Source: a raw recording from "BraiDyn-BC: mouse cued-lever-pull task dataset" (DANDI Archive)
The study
25 water-restricted, head-fixed mice were trained over 15 sessions to pull a lever with the right forelimb within 1 s of a tone and hold it for water. The collection links cortex-wide activity to movement and to behavioural change during learning.

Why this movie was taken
It is one excerpt of many, not chosen for its content: training day 2, awake female VG1-GC#87 (VGluT1-Cre::Ai162, 93 days old; 80 of 109 trials rewarded that session). GCaMP6s in excitatory neurons reports population calcium, not single cells, through the intact skull. Olfactory bulbs are at top, visual cortex at bottom, left hemisphere on the left. Left panel: blue-excited fluorescence, fixed contrast. Right panel: blue minus violet dF/F against each pixel's 25th percentile in this clip, -12.4% (black) to +40.0% (white), brighter = more active; some blood-flow signal remains on vessels. 199 frames, 0-59.4 s, about 0.3 s apart, each averaging 9 raw frames, so faster events are blurred. Spatial scale not recorded. Tones (0.2 s) at 3.9, 8.6, 50.5, 54.9 and 59.2 s, all missed, no water. Lever pulls are logged between 10.8 and 47.2 s; lick contacts at 0.1-9.6 s and in bouts from 12.0 to 52.5 s.

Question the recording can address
Does activity across the dorsal cortex change around tones, lever pulls, licking or body movement, and if so where and when?

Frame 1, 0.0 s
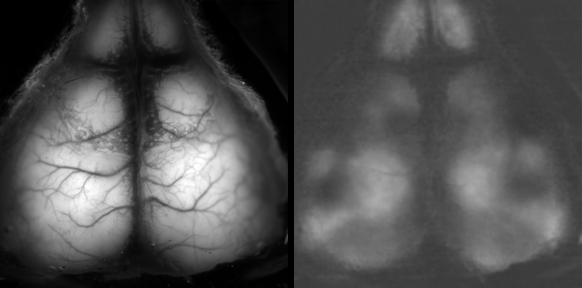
The dorsal cortex of this awake mouse is already active before the first tone, in a regional pattern that nearly mirrors across the midline. Its VGluT1 excitatory neurons carry GCaMP6s, which brightens when spiking lets calcium into the cell. Each patch pools the somata, dendrites and axons of many neurons, so it reports local population activity with a decay of about a second, not individual spikes.

Sensory areas receive thalamic input, frontal motor areas help drive the forelimb and tongue, and callosal axons and shared arousal signals couple the hemispheres. The experiment asks how these areas engage around tones, pulls and licks on only the second training day, when the tone-pull association is probably still weak.

At this moment the calcium signal is highest in medial parietal cortex, probably hindlimb and trunk somatosensory cortex with adjoining association areas, in a posterolateral band near auditory and lateral visual cortex, and in the olfactory bulbs. Frontal cortex is only modestly raised, and a lateral region, probably within the whisker barrel field, stays near baseline. No tone or pull has been logged yet, but licking is recorded from 0.1 s, so ongoing orofacial or body movement, sniffing or arousal could explain this state; one frame cannot separate them.

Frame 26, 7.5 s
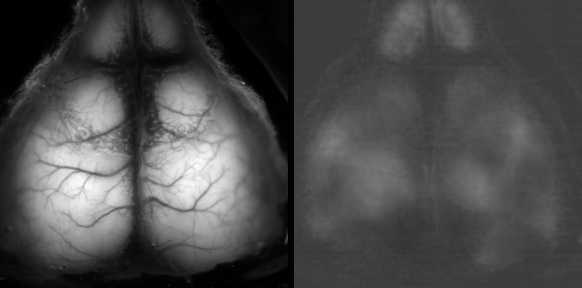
The cortex swells into a strong limb-somatosensory episode and then drops out of its widespread active state, while a lateral sensory patch on each side stays engaged. At 1.5-2.1 s frontal cortex and limb-parietal cortex rise together, the latter more on the left, where it reaches about 20%. Most areas then dim by 3.3-3.6 s, before the 3.9 s tone, so the tone cannot have started the decline. Medial parietal activity nearly disappears at 5.7-6.3 s and partly returns by 7.5 s, whereas visual cortex remains low. The fall outlasts GCaMP6s decay, suggesting less sustained excitatory firing, perhaps as limb movement or arousal eased; residual blood-flow signal may contribute.

The anterolateral patches, probably orofacial somatosensory cortex, persist and now stand out, with the right stronger at 6.3 s. Lick contacts continue through this period, so tongue and lip feedback could sustain them, but licking alone poorly explains the initial widespread activity. The olfactory bulbs dim after 3.6 s and recover slightly by 7.5 s, possibly with changing sniffing. No auditory response to the missed tone appears: the posterolateral signal falls after 3.9 s.

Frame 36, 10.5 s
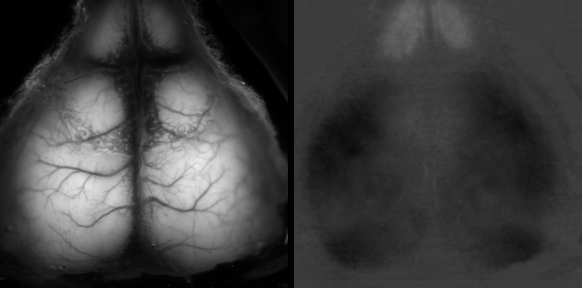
The cortex shows a brief, broad rise around the second missed tone, then a deep drop in activity as licking ends. Before the 8.6 s tone, medial parietal cortex stays active while the anterolateral, probably orofacial, patches fade by 8.4 s despite ongoing lick contacts, so licking does not hold them at a steady level. At 9.0 s frontal and visual areas and the posterolateral band brighten on both sides. Timing fits a tone-linked auditory or arousal response, but spots in that band were already active and a movement could do the same.

Activity contracts to parietal and lateral sensory cortex by 9.6 s, the last lick contact, then falls below baseline by 10.5 s, most strongly in lateral frontal-orofacial and posterior visual cortex. Excitatory firing has probably been withdrawn there as orofacial movement or arousal dropped, though uncorrected blood flow may deepen the dip. The olfactory bulbs stay raised, arguing against uniform dimming. This drop precedes the first logged pull at 10.8 s; whether it belongs to pull preparation is unclear.

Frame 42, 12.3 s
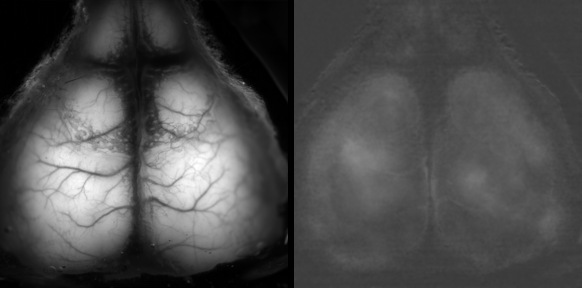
The cortex recovers from its trough unevenly, and by 12.3 s a left-sided sensory focus dominates as the mouse pulls the lever. Medial parietal cortex leads at 10.8-11.1 s, around the first, very brief pull at 10.8 s, and visual cortex rises with it while lateral frontal-orofacial cortex stays suppressed. Frontal areas join at 11.4 s, most areas dim again at 11.7 s, and a right lateral sensory region briefly falls below baseline. This staggered order argues against a single global arousal signal or blood-flow change.

The left focus, already visible at 11.4 s, strengthens through 12.0-12.3 s, just as the right forelimb starts a longer pull at 11.9 s. It reaches about 8% at 12.0 s against 1% on the right. Its position suggests forelimb somatosensory cortex, contralateral to the pulling limb, so touch and proprioceptive feedback from the lever, with motor drive, probably contribute; its start half a second early would suit preparation or reaching. Licking resumes at 12.0 s as frontal cortex brightens on both sides, so orofacial movement could add to the broader rise. The olfactory bulbs meanwhile fade to near baseline, out of step with the cortex.

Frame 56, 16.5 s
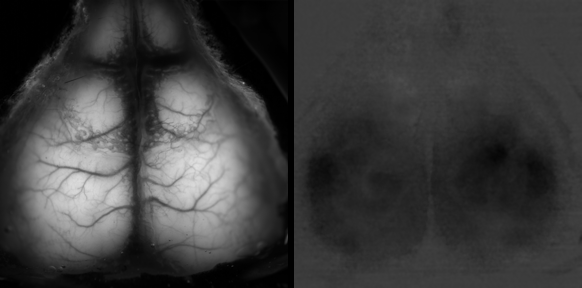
The cortex passes from the left-sided sensory focus into a stronger, bilateral parietal-somatosensory episode, then drops abruptly below baseline as pulling and licking stop. By 13.8 s, in a short gap between pulls, activity has settled in medial parietal patches on both sides, larger on the left, while visual cortex sags. The patches grow through 14.1-15.0 s and the posterolateral bands join. This build-up runs with brief pulls at 14.0-14.4, 14.9 and 15.3 s and licking until 15.0 s, so forelimb, hindlimb and postural feedback probably drive it; no tone occurs. The olfactory bulbs rise from 12.9 s, before this peak, perhaps with sniffing.

By 15.9 s midline and visual cortex have dimmed while lateral sensory cortex lingers; by 16.5 s the latter is darkest on both sides, frontal cortex stays near baseline and the bulbs have faded. This low arrives about 1.2 s after the last pull, as the load sensor falls to a fifth of its session average, so loss of movement-related drive is its likeliest cause. Unlike the 10.5 s trough, it centres on somatosensory cortex. Delayed blood inflow after the peak, incompletely corrected, could deepen it.

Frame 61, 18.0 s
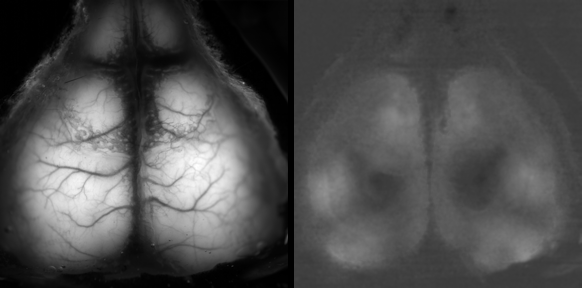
The cortex re-engages around a depressed limb-somatosensory core just as a new bout of pulling and licking starts. That core, medial parietal cortex extending forward and laterally on both sides, sinks further until 17.4 s, deepest on the right, while the mouse is nearly still and neither pulls nor licks. Lateral sensory cortex recovers only partly. These regions overlap those most active at 14.4-15.0 s, so their low probably reflects withdrawn drive after that episode, deepened by incompletely corrected blood inflow, which peaks seconds after firing.

Posterior visual cortex flickers up at 16.8 s and frontal cortex rises faintly, but neither holds. From 17.7 s medial frontal and posterolateral visual areas rise together, about 0.3 s before the lick contacts at 17.9 s and the pull at 18.0 s. By 18.0 s lateral sensory patches, probably whisker-related, join strongly on both sides, and the core lifts towards baseline. The lead fits movement preparation or the start of reaching and whisking, with limb cortex waiting for feedback; arousal could do the same. Medial frontal activity is stronger on the left, perhaps right-forelimb motor drive. The olfactory bulbs stay at or slightly below baseline, so sniffing-linked input is not obviously recruited.

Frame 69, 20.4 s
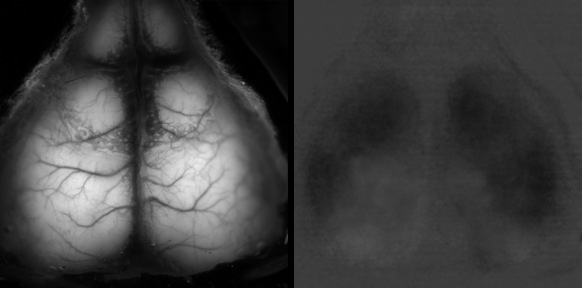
The cortex completes its re-engagement at the start of the pull, then shuts down from front to back although pulling and licking continue. At 18.3 s activity spreads almost everywhere and fills in the limb-somatosensory core, so its earlier low was reversible within a fraction of a second. By 18.9 s frontal cortex is back near baseline while limb-somatosensory patches and visual cortex stay raised. Visual cortex outlasts them, remaining the main active area at 19.5 s, perhaps sustained by arousal or visual input.

Medial parietal cortex recovers weakly by 20.1 s, more on the left, while frontal cortex sinks. By 20.4 s lateral sensory cortex joins it, as in the 10.5 s trough but with visual cortex largely spared. The pull lasts until 20.6 s and lick contacts run through this whole period, so the cortex responds mainly to the start of the bout and not in proportion to its duration; holding the lever may demand little drive. Delayed blood inflow to recently active areas could deepen the dip. The olfactory bulbs rise from 18.9 s, after the cortical peak, and fade by 20.4 s, possibly with sniffing. No tone occurs here.

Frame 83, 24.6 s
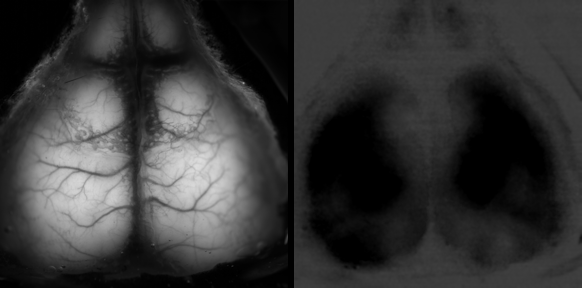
The cortex fires two short, local sensory episodes and, once pulling and licking end, sinks into the deepest and most widespread trough so far. At 20.7-21.0 s a compact focus appears in right lateral cortex, probably the barrel field, suggesting left whisker contact or movement. By 21.6-21.9 s it has gone and limb-somatosensory and medial parietal cortex light up on both sides, more on the left, as at 13.8-15.0 s. Two short pulls, at 21.3-21.6 and 21.9-22.6 s, span this episode, so right-forelimb drive and feedback with postural adjustment probably cause it. The patches nearly vanish by 22.5 s; licking has stopped at 22.1 s.

Activity then falls in stages: frontal and lateral cortex lead at 22.8-23.1 s, most areas follow by 24.0 s, and lateral frontal and somatosensory cortex reach the display floor at 24.3-24.6 s. Raw fluorescence dims too. Excitatory firing has probably dropped broadly with the pause in pulling, but delayed blood inflow could contribute. Local inflow after the limb episode cannot explain the early frontal fall; a brain-wide vascular response could. Medial frontal and right visual cortex are less depressed at the end, and the olfactory bulbs now dip as well.

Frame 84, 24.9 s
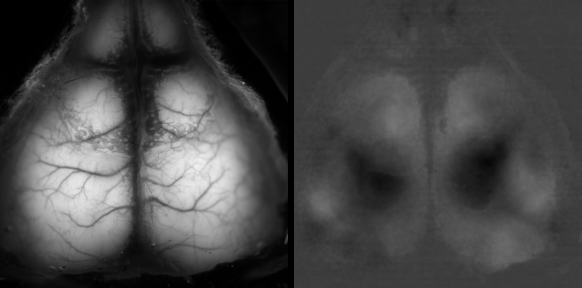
The cortex rebounds from its deepest trough within one 0.3 s step, at the moment the mouse starts to pull again (24.9 s) and lick (25.0 s), but unevenly. Medial frontal cortex on both sides, lateral sensory patches, the posterolateral bands and right posterior visual cortex rise above baseline, while orofacial somatosensory cortex only returns to about baseline. A sudden, widespread return of excitatory firing fits, since GCaMP6s rises quickly. Blood volume usually changes over seconds, so this speed weakens the brain-wide vascular explanation offered for the trough at 24.6 s.

The limb-somatosensory and adjoining parietal core lifts but stays well below baseline, more so on the right. It overlaps the areas active at 21.9 s, repeating the sequence at 15.0-17.7 s: a limb episode, then a lingering local low as surrounding cortex re-engages. Because the pull has only just begun, limb feedback may not yet have built up; residual blood inflow could also contribute. No tone occurs, so the movement is self-started, and preparation, whisking or arousal around its onset probably triggers the rebound. The olfactory bulbs return nearly to baseline without clear activation.

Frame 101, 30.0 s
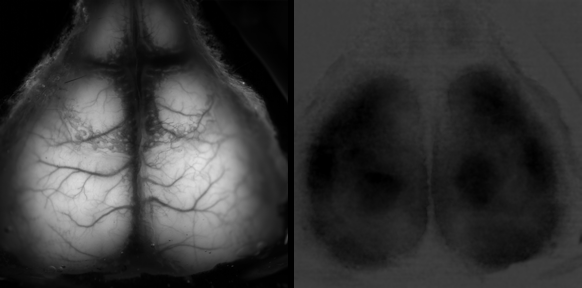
The cortex completes its pull-onset activation, builds a second, right-weighted limb-sensory episode as pulling continues, then falls into a trough that spares almost no cortical area. At 25.2 s activity is broad, strongest in the lateral sensory patches, and by 25.8 s the limb core is active too, so the earlier low was again reversible. After a lull at 26.4 s, as the first pull ends, both parietal-somatosensory territories and visual cortex climb to a peak at 27.9 s, during pulls at 26.8-27.4 and 27.7-28.3 s. A focus in right limb cortex outlasts its surroundings to 29.4 s. The right hemisphere mainly represents the left body, so left-limb or postural feedback must accompany the right-forelimb pull; no tone occurs.

Most of the cortex dips at 28.8 s, briefly recovers around the last short pull (28.9 s), and falls again from 29.4 s with frontal cortex in the lead. By 30.0 s raw fluorescence dims too, and this time visual and medial frontal cortex also fall, with lateral sensory and medial parietal cores lowest. The low follows the last lick (28.2 s) and pull, so withdrawal of movement-related drive is plausible, though blood inflow could deepen it. The olfactory bulbs, raised from 25.8 to 28.2 s, return only to about baseline, arguing against uniform dimming.

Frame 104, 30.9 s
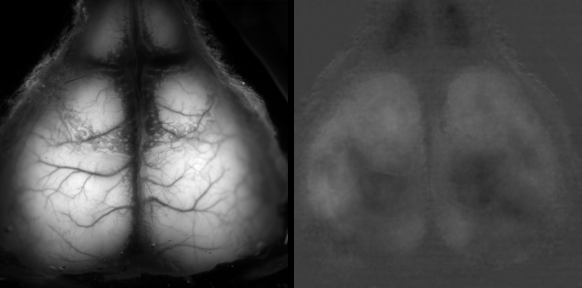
The cortex climbs out of its trough from the front as the next pull and lick bout begins, leaving the limb-somatosensory core behind for the third time. At 30.3 s frontal cortex is already lifting while limb-somatosensory, lateral sensory and lateral visual cortex sink further, the core nearing the display floor. Frontal and posteromedial cortex, probably retrosplenial or medial visual, rise slightly above baseline by 30.6 s, just before lick contacts and a pull start together at 30.8 s. By 30.9 s frontal activity is modest on both sides, and a left posterolateral focus, near auditory or whisker cortex, exceeds its right partner.

Frontal cortex also led the final fall at 29.4 s, so its excitatory drive seems to switch earlier in both directions. With no tone here, its lead of about 0.3 s over the pull fits movement preparation, though small unlogged movements or arousal could share it. The core only approaches baseline, lower on the right, where the limb episode was stronger; that fits local after-activity suppression, feedback that has not yet arrived, or incompletely corrected blood inflow. The olfactory bulbs fall below baseline as cortex rises, so the rebound is not uniform brightening; reduced sniffing-linked input is possible.

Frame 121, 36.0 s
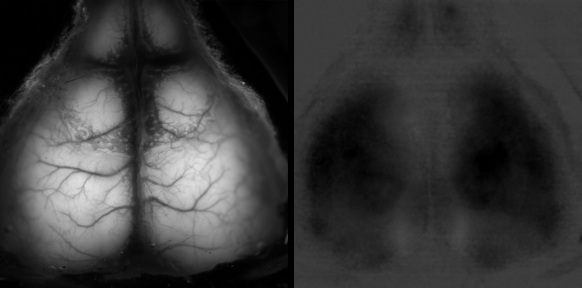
The cortex completes its pull-onset activation, builds another bilateral limb-somatosensory episode during repeated pulls and then collapses when they stop. At 31.2-31.5 s, during the 30.8-31.4 s pull, activity covers nearly the whole cortex and fills in the limb core. By 31.8 s frontal cortex has faded while limb cortex stays active, more on the right. After a lull at 32.7 s, pulling resumes (32.8-33.9 s), licking follows at 32.9 s, and a right limb-area focus returns by 33.3-33.6 s. During the next pull (34.2-34.9 s) both parietal-somatosensory territories and visual cortex peak at 34.5 s, with frontal cortex only modestly raised. The right-sided focus during right-forelimb pulls, as at 27.6-29.4 s, points to left-limb or postural movement alongside the pull; no tone occurs. The olfactory bulbs rise with this peak, perhaps with sniffing or arousal.

Activity ebbs by 35.1 s, just after the last lick and pull, then lateral frontal and somatosensory cortex plunge by 36.0 s, deepest in the right limb area. Raw fluorescence and the bulbs dim too. Medial frontal and posteromedial cortex are relatively spared, resembling the 24.6 s trough. Excitatory firing probably dropped as movement ended, with incompletely corrected blood inflow deepening the low.

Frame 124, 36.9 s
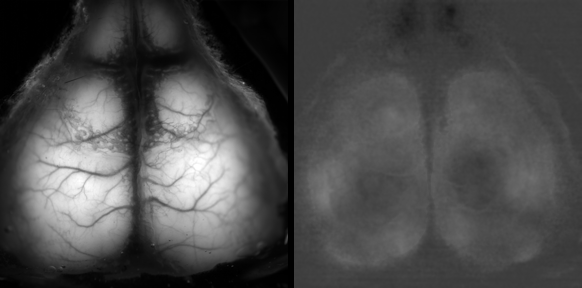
The cortex reaches the bottom of its trough and then re-engages from medial frontal cortex outward as the next pull starts, with limb-somatosensory cortex last for the fourth time. At 36.3 s lateral frontal and somatosensory cortex sink to the display floor, while a left medial frontal focus, probably secondary motor cortex, already edges above baseline. By 36.6 s its right partner and posteromedial cortex rise, with lateral sensory patches following. Pulling and licking both begin at 36.7 s, and by 36.9 s modest activity covers frontal, posterolateral and visual cortex on both sides, strongest in the lateral patches, probably whisker or auditory areas.

Such opposite changes, then recovery from the floor in 0.6 s, point to returning excitatory firing more than slow blood-volume change. No tone occurs, so this is a self-started pull. The left medial frontal lead, 0.1-0.4 s before lever movement and contralateral to the pulling limb, suits its preparation, though arousal or whisking could contribute. The limb core only approaches baseline, lower on the right where the preceding episode was focused, fitting late limb feedback, local after-suppression or residual blood inflow. The olfactory bulbs stay below baseline.

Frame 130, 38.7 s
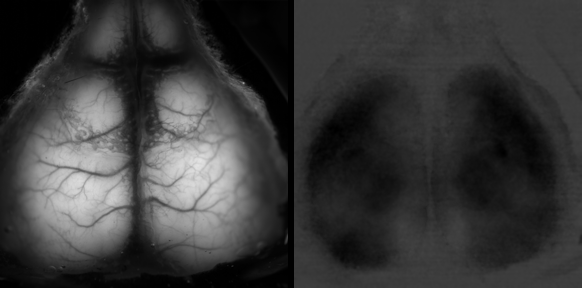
The cortex turns its pull-onset activation into a short limb-somatosensory episode that lasts as long as the pull, then collapses again only 2.4 s after the last trough. By 37.2 s the depressed core has filled in while lateral sensory and posteromedial cortex, probably retrosplenial or medial visual, stay active. Lick contacts end at 37.0 s but the pull continues to 38.0 s, and activity concentrates in an oblique left somatosensory band at 37.5 s and in limb areas on both sides at 37.8 s, as frontal cortex fades. Forelimb drive and feedback from the pull, with bilateral postural feedback, fit this better than licking; no tone occurs.

Limb cortex is the last to fade at 38.1 s, just after the lever is released. By 38.7 s lateral frontal-orofacial and somatosensory cortex are near the display floor, with left lateral visual cortex also low, while medial frontal and posteromedial cortex are relatively spared. Raw fluorescence dims too. A trough this deep after a modest episode suggests widespread loss of movement-related excitatory drive, since local after-suppression or inflow explains it poorly; a brain-wide vascular contribution remains possible. The olfactory bulbs return to about baseline as cortex falls.

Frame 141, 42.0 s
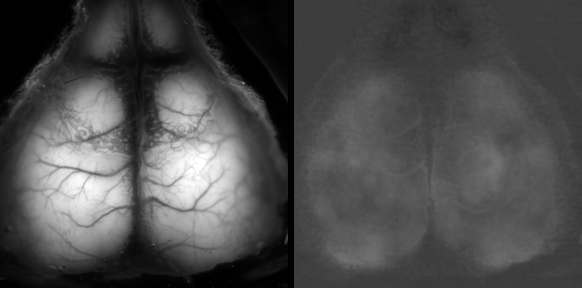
The cortex swings between low and active states, roughly every 1-1.5 s, through one weak pull and the start of a second, and ends in its broadest activation since the 38.7 s trough. Frontal and posteromedial cortex recover by 39.3 s, as a pull (39.1-40.6 s) and licking (from 39.2 s) begin, while the limb-somatosensory cores lag. At 39.9-40.2 s activity falls again, now deepest in visual cortex and the cores, although pulling and licking continue. Visual cortex then leads the rise at 40.5-40.8 s, before lateral frontal and somatosensory cortex plunge at 41.4 s, after the lever is released.

A second pull starts at 41.6 s, and by 42.0 s frontal, sensory and visual areas are active together, with a focus in right limb-parietal cortex. The load sensor averages only 0.4 of its session mean from 38 to 42 s, so this pull engaged little of the body, which may be why it recruited the cortex so weakly. Such rapid reversals fit population firing switching on and off better than slow blood-volume change, though vessel outlines show some residual blood signal. The cores stay low through two swings without a strong limb episode, weakening after-suppression as their sole explanation. The olfactory bulbs remain below baseline, perhaps receiving less sniffing-linked input.

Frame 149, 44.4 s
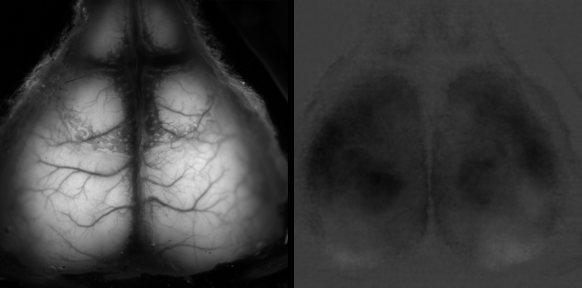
The cortex builds its strongest limb-somatosensory episode so far during a pull, then collapses when the pull ends while visual cortex stays partly engaged. The right limb-parietal focus strengthens at 42.3 s within a broad rise. By 42.6-42.9 s both limb-parietal cores reach about 20%, with visual cortex also raised but a lateral patch on each side, probably barrel field, weaker. This peak falls inside the 41.6-43.0 s pull and a lick bout ending at 43.1 s, and the load sensor averages 1.8 times its session mean for 42-44 s. Vigorous pulling with whole-body postural feedback is therefore the likeliest driver; no tone occurs.

Frontal cortex fades by 43.2-43.5 s, while limb cortex, the posterolateral bands and visual cortex persist. Posteromedial cortex, probably retrosplenial, then dips from 43.5 s, unlike several earlier declines that spared it. By 44.4 s lateral frontal-orofacial and somatosensory cortex and the left limb-parietal core are lowest, and raw fluorescence dims. Excitatory firing has probably dropped with the movement. The left core falls slightly deeper although the right was more active, so after-suppression or blood inflow scaled to local activity explains this poorly. The olfactory bulbs rise by 42.6-42.9 s and outlast the cortical peak, perhaps with sniffing, then return to about baseline.

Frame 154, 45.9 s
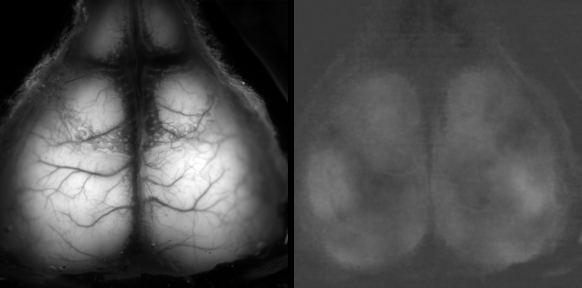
The cortex completes its collapse during a still pause, then re-engages within a second around the next pull, again leaving limb-somatosensory cortex behind. By 45.0 s lateral frontal-orofacial and somatosensory cortex reach the display floor and visual cortex, previously engaged, falls below baseline. At 45.3 s medial frontal and posteromedial cortex are back at or just above baseline, so their firing has probably resumed first, before the pull and lick contacts that start together at 45.7 s.

A suppressed strip then remains on both sides, probably running from orofacial through forelimb to hindlimb and trunk cortex. Lateral sensory patches beside it, probably barrel field with nearby auditory cortex, strengthen through 45.6 s and stay strongest at 45.9 s as activity spreads almost everywhere. The strip represents the very parts about to move, so it seems to wait for movement and its feedback, while whisking, preparation or arousal could engage the surrounding areas first. In other work, motor cortex was inhibited in the seconds before self-initiated lever pulls (PMC9671502). Residual blood signal could exaggerate the contrast.

The core rises just above baseline only at 45.9 s, during the pull, with the two sides now similar. The olfactory bulbs darken from 44.7 s and regain baseline only at 45.9 s, so the rebound does not begin there.

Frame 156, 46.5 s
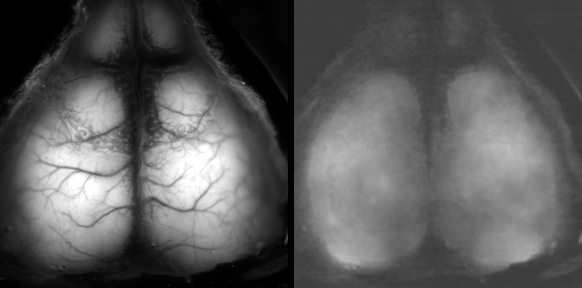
The cortex turns its patchy re-engagement into the strongest widespread activation of the clip so far within 0.6 s, now recruiting the limb and orofacial cortex it had left behind. At 46.2 s the lateral sensory patches hold while the suppressed strip fills in, so activity becomes nearly even across each hemisphere. By 46.5 s lateral somatosensory and frontal cortex rise strongly on both sides, the orofacial and forelimb areas to over 20%, with right limb-somatosensory cortex prominent and the posterior edge of visual cortex also bright. Posteromedial cortex, probably retrosplenial, rises least.

Raw fluorescence brightens too, and the speed fits synchronous excitatory firing. A brief pull has just ended (45.7-46.0 s) but lick contacts continue from 45.7 s, so tongue and jaw drive with mouth feedback can explain the orofacial surge. The load sensor averages 1.7 times its session mean from 46 s, so wider body movement and arousal probably explain the rest; no tone occurs, and the bilateral spread is not specific to the right forelimb. The olfactory bulbs lift slightly above baseline only at 46.5 s, after the cortex, perhaps with sniffing.

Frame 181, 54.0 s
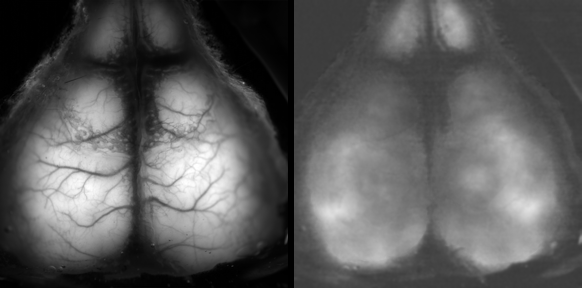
The cortex enters a sustained high state, far stronger than anything earlier, and shifts its centre from limb to frontal-orofacial and then to posterolateral sensory cortex. Mean activity climbs to about 21% at 47.1-48.3 s, after licking and a last brief pull end at 47.2 s, and never falls below 10%. Limb-parietal cortex peaks at 47.4-47.7 s on both sides. Activity then moves forward and laterally, and by 50.4 s lateral frontal and probable orofacial somatosensory cortex dominate while posteromedial cortex, probably retrosplenial and medial visual, is back at baseline. No lick contact is logged between 47.2 and 51.6 s, so licking does not sustain this state. The load sensor stays at 1.4-1.7 times its session mean, so body or face movement with arousal, or licking that misses the sensor, is likelier.

After the missed 50.5 s tone posteromedial cortex rises from about 1% to 12% within 0.6 s, and frontal, limb and visual areas gain a little. A tone-linked arousal or alerting response could do this, but no distinct auditory focus appears and a similar rise comes at 53.4 s without a tone. Frontal-orofacial activity falls by 52.2-52.5 s, during a lick bout (51.6-52.5 s), further separating it from lick contact. By 53.7-54.0 s lateral sensory bands dominate posterolaterally, near barrel, auditory and lateral visual cortex, with strongly raised olfactory bulbs; whisking with sniffing could explain both.

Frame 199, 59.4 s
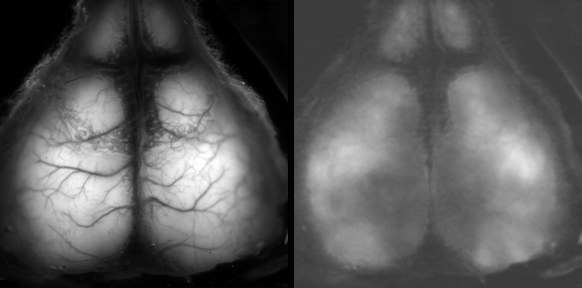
The cortex stays engaged along its frontal and lateral margins while medial parietal cortex withdraws, a high state without the earlier deep troughs. From 54.6 s frontal cortex joins the lateral bands on both sides, climbing from about 9% to 26% by 55.5 s, while posteromedial cortex has dimmed. This resembles 50.4 s, and again no licks or pulls are logged; whisking, other face or body movement, or sustained arousal could maintain it, with the load sensor still slightly above average.

The posterolateral foci were already bright before the 54.9 s tone, so they are not clear auditory responses. The frontal rise starts just before the tone and is steepest with it, so it could be tone-linked or part of a movement already under way. Activity ebbs through 57.6 s, and the left parietal core falls to about baseline at 58.2 s while its right partner stays raised. At 58.5-58.8 s patches in probable orofacial-whisker somatosensory cortex strengthen on both sides, posteromedial cortex rises and the core refills. All this precedes the 59.2 s tone, so it cannot be a response to it; by 59.4 s activity is already easing, too soon to judge any. The olfactory bulbs decline after 56.7 s but remain raised.

